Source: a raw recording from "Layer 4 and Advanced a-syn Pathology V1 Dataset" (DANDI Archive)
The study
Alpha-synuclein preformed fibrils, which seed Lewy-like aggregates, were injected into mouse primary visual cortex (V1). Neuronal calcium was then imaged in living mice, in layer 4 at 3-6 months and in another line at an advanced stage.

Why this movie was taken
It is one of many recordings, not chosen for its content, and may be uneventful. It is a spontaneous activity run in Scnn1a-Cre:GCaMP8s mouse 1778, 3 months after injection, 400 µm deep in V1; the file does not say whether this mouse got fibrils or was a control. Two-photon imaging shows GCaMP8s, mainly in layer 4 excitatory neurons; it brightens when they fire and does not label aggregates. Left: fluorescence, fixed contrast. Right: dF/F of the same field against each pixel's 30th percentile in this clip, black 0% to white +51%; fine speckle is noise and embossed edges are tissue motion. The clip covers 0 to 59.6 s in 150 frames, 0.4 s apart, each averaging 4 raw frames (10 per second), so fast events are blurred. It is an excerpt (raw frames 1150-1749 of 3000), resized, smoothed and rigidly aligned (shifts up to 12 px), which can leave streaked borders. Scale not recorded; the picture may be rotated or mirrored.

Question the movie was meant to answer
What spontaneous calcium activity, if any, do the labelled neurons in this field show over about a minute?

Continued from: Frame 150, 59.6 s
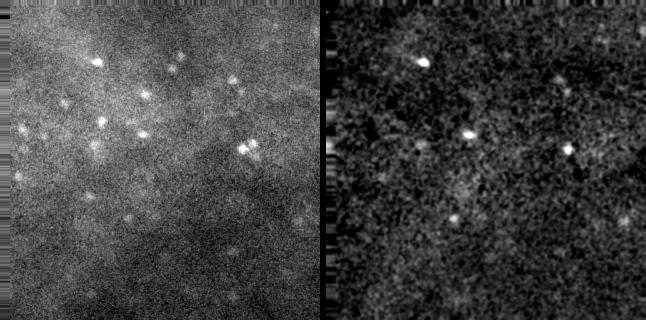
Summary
Layer 4 excitatory neurons receive thalamic and recurrent local input, and inhibitory neurons restrain them. Spiking admits calcium, which brightens GCaMP8s until pumps and exchangers clear it. At 0 s only a few somata were weakly raised. Firing then passed among scattered neurons in staggered episodes, from under a second to several seconds. About a dozen cells overlapped at 14.8-15.2 s and again near 23.6 s, but most labelled neurons did not join. Some cells fired repeatedly: the soma below the bright pair had separate episodes near 29.6 and 34-35 s.

For about 40 s the same cells stayed in view. The brain then shifted sideways from 40 s and, between about 42 and 52 s, the imaging plane itself changed and did not return: 11 of 38 clearly visible somata lost about half or more of their contrast, others appeared, and the tissue between them changed texture. The densest overlap (47.2-47.6 s) and the cells that then stayed bright arose during this change, so part of that brightness may be cells entering the plane. Field-wide dF/F swings, as at 20.4-20.8 s, were nearly even and came without movement before 40 s; they reflect neuropil or brightness and do not show that neurons fell silent.

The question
The movie answers this partly. It clearly shows sparse, mostly asynchronous spontaneous calcium transients in single layer 4 neurons, with occasional overlapping groups and no convincing field-wide somatic event. The strongest evidence comes from compact somata that rise and fall while the plane is stable: the soma below the cluster at 9.6-10.4 and 23.2-25.2 s, the soma below the bright pair at 29.6 and 34.0-34.8 s, and the groups at 14.8-15.2 and 23.6 s. Late on, the lower bright-pair soma, steady until 57.6 s, nearly doubles its contrast by 58.0 s. Weak signals, neuropil activity and exact event rates stay uncertain because of noise and 0.4 s averaging, and after about 44 s new brightness is not proof of firing. dF/F also cannot give spike counts or reveal activity that stays high throughout. Treatment is unknown, so no synuclein effect can be inferred.

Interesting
1. Two adjacent neurons rose together at 47.2, 50.8 and 52.4 s, while only the larger was strong at 49.6 s. They may share input. Confidence is low: the larger one followed a separate mid-field cell about as closely over 46.8-57.6 s, so the pairing is not special here, and the plane was changing. Correlations across the full recording against shuffled data, after motion correction, would test this; paired recordings could test connection.

2. One neuron, faint for 44 s, stepped up at 45.2-47.2 s and stayed bright to the end. Confidence is high that the signal persisted but low that spiking sustained it, because the step came with the change of plane and the signal is near the display ceiling. In awake mice, axial motion is a known source of artefact that lateral alignment does not remove [PMC7318612]. A calcium-insensitive second fluorophore or a reference volume would separate the two; comparing known fibril and control mice would test relevance to pathology.

3. The stable-plane groups at 14.8-15.2 and 23.6 s each recruited about a dozen cells, against a handful at most other times. Shared input or arousal could do this, or chance overlap of independent bursts. Confidence in the overlap is moderate and in any cause low. Locomotion is not an obvious explanation: in darkness, excitatory V1 neurons were largely unresponsive to it [PMC5030095], and lighting here is not stated. Pupil and running records, with shuffled event times, would test it.

